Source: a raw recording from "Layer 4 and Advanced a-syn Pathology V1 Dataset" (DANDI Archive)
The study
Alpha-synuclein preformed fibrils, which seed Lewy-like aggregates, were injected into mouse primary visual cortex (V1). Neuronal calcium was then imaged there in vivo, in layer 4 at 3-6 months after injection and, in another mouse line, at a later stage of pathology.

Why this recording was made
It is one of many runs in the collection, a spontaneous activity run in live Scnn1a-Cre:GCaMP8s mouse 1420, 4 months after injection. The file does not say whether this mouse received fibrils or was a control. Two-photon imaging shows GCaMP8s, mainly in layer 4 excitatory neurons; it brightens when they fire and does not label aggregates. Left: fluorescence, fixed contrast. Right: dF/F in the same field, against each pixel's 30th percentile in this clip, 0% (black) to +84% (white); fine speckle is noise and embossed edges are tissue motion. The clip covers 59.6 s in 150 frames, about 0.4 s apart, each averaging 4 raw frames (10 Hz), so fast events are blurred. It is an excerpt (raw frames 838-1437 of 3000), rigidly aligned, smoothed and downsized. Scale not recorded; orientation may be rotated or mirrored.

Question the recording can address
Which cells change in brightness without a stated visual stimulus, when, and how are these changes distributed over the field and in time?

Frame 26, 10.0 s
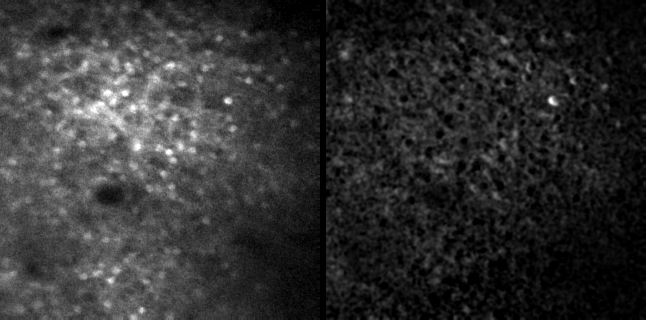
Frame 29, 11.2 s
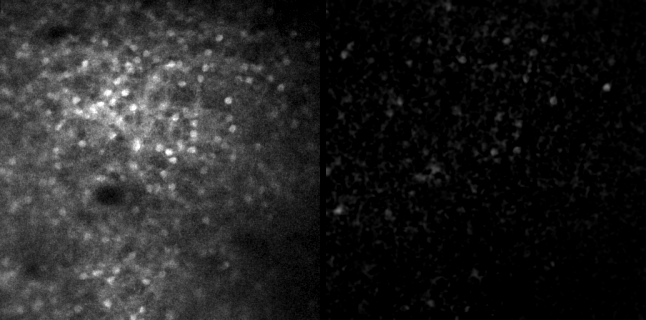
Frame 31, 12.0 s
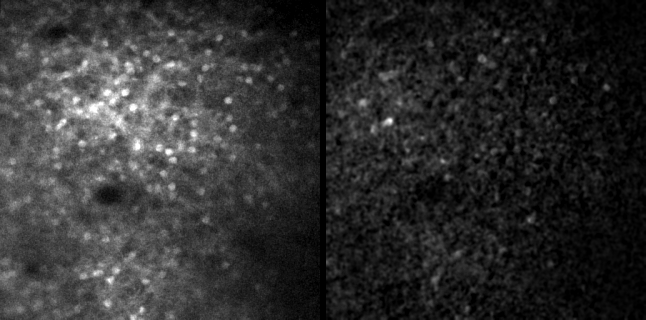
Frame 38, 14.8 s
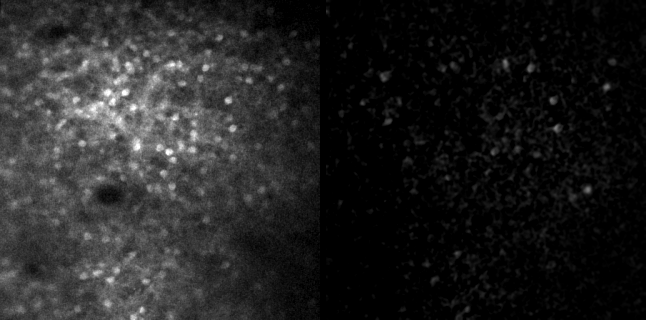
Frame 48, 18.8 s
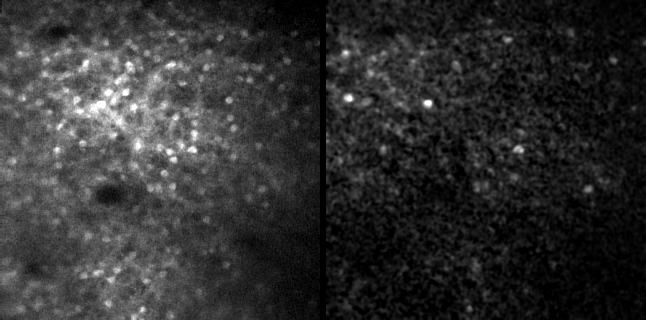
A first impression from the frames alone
The same three patch neurons are repeatedly active together, with a different leader each time. Seen: the outer-margin site, the margin site and the deep patch site are all raised at 18.8, 37.2, 41.6-42.4 and 47.6 s. The two marginal sites also appear together without the deep cell at 10.0 s and again at 59.6 s, when the deep site is at most faint. The strongest member changes: margin and deep at 18.8 s, deep at 37.2 s, outer-margin and deep from 41.6 s. The notes describe only the deep-margin pair. Inference: this could be a small recurrently or thalamically linked subset whose onset is shared while duration is set cell by cell. The weak appearances lie in haze, so chance and contamination remain. Recurring spontaneous ensembles in V1 are known in general, so the interest lies in the loose membership within layer 4.

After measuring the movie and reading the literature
Three visual-cortex neurons brighten together, with company
In one minute of ongoing activity in mouse visual cortex, three chosen neurons are bright together in two main periods, but other cells are usually more active then too, and trios this well matched arise often enough in time-shifted data that no special group is shown.

The first reader saw three layer 4 neurons brighten together with a changing strongest member, and proposed a small linked group. The brightening is real; the group is not shown.

After registration and local neuropil subtraction, all three cells are raised at all four listed times, and the two marginal cells rise without the deep one at 10.4 s. Haze does not explain most of this: nine of nine changes peak on the soma, and 60 background spots treated alike rarely exceed 0.09 dF/F. The margin cell's faintest rises, at 10.4 and 59.6 s, remain doubtful.

But these are not four independent events. The deep cell stays up from 31.6 to 50.4 s, so three of the four times share one epoch; outside the two main epochs only one all-three frame is left. The strongest cell is margin, deep, outer, then deep again, three leaders in four. Four of 84 active cells, not three, meet the same criterion.

The test the claim most needs comes out against it. Because the trio was chosen by eye, it must beat the best trio found by chance. Across 12 choices of baseline and threshold it never does (search-corrected p 0.135 to 0.985). Outside the two epochs the deep cell no longer follows either partner (r 0.06 and 0.09), and only the two marginal cells stay correlated (0.68).

Not everything favours my reading. As a pre-chosen trio it beats time-shifted data in 8 of 12 settings, and jitter of a few seconds removes the overlap. More of the field is active in triplet frames (26% against 14% of other cells), yet that predicts only 13.8 of the 29 shared frames. At 41.6 and 47.6 s the field is only modestly active, and at 10.0-10.4 s it is at the 41st percentile. A linked pair or group therefore stays possible, at about 10%.

The likeliest account, at about 65%, is a selected trio within generally raised activity that recruits cells unevenly. Its cause is untested: no behaviour or input was recorded, the mouse's treatment is not stated, and the 3000-frame run was not available. The short excerpt could itself have produced an apparently recurring trio; averaging over 0.4 s also hides the order of onset.

None of the other five fields matches, so recurrence of these cells is untestable; triplet excess as a class is clear in three of five. Spontaneous V1 ensembles with partly changing membership are known in layer 2/3, and variable spontaneous groups in auditory layer 4. What is left as new is one unproven example in V1 layer 4.

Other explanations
1. Chance overlap of long events in a selected trio, without shared drive: about 20%. For: long plateaus, 2 epochs, search p 0.135-0.985. Against: single-trio shift and jitter tests.
2. A small linked subset (recurrent or thalamic): about 12%. For: 29 frames against 13.8 given population rate; duty-matched percentile 99.5 by frames; the O-M pair correlates 0.68 outside both epochs. M-D is 0.64 when only the strong O and M periods are masked. Against: M-D falls to 0.09 and O-D to 0.06 outside both epochs; percentile is only 90 by observed/expected; O's best partners are (70,129) r=0.89, (233,157) 0.79 and (170,161) 0.79; O is M's 14th partner and M is O's sixth in the masked data.
3. Haze or motion: about 3%. For: M's two faintest rises. Against: soma profiles, control spots, registration.
4. A fibril effect: untestable, treatment not stated.
Processing: 4-frame averaging blurs order below about 0.4 s and could turn a fast sequence into coincidence; it cannot mix sites 43-96 px apart. The 60 s excerpt is a real risk: few events, a baseline set within the clip, and lost overlap at a higher baseline (29 to 15 frames at the 50th percentile, search p 0.985). It is single-plane data, so no projection; display saturation flattens D, so its rank as 'leader' is uncertain.

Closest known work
Nearest: PMC8376248 (opened, passages): spontaneous V1 ensembles in awake mouse L2/3; stable ensembles keep over 60% of their neurons across days, others are lost or join, and some neurons belong to more than one. Same: recurring spontaneous groups with loose membership. Differs: L2/3, multi-day, formal detection.
PMC6737089 (opened, passages): spontaneous L4 and L2/3 ensembles in awake mouse auditory cortex, highly variable in size, with heavy-tailed pairwise correlations. Differs: auditory cortex, no named trio.
PMC8643497 (opened, passages): striatal fibrils raise spontaneous activity and whisking-related synchrony in S1 L2/3, with no correlation change in stationary epochs. Differs: area, layer, group comparison.
PMC5883328, PMC11575896 (openings only): arousal or running modulates V1.
Left as new: only an unproven example in V1 layer 4, one mouse and one minute.

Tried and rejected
Haze for the weak members: rejected for most events. Motion: registration stable; the lowest-quality frames 55, 56 and 81 are not triplet frames. Left-panel trace for D: rejected, saturated. Population rate as the full account: rejected, it predicts 13.8 of 29 frames. Single-trio shift p as proof of a group: rejected because the trio was selected. Same cells in the other runs of mouse 1420: no field match (controls). First registration script failed and was rewritten.

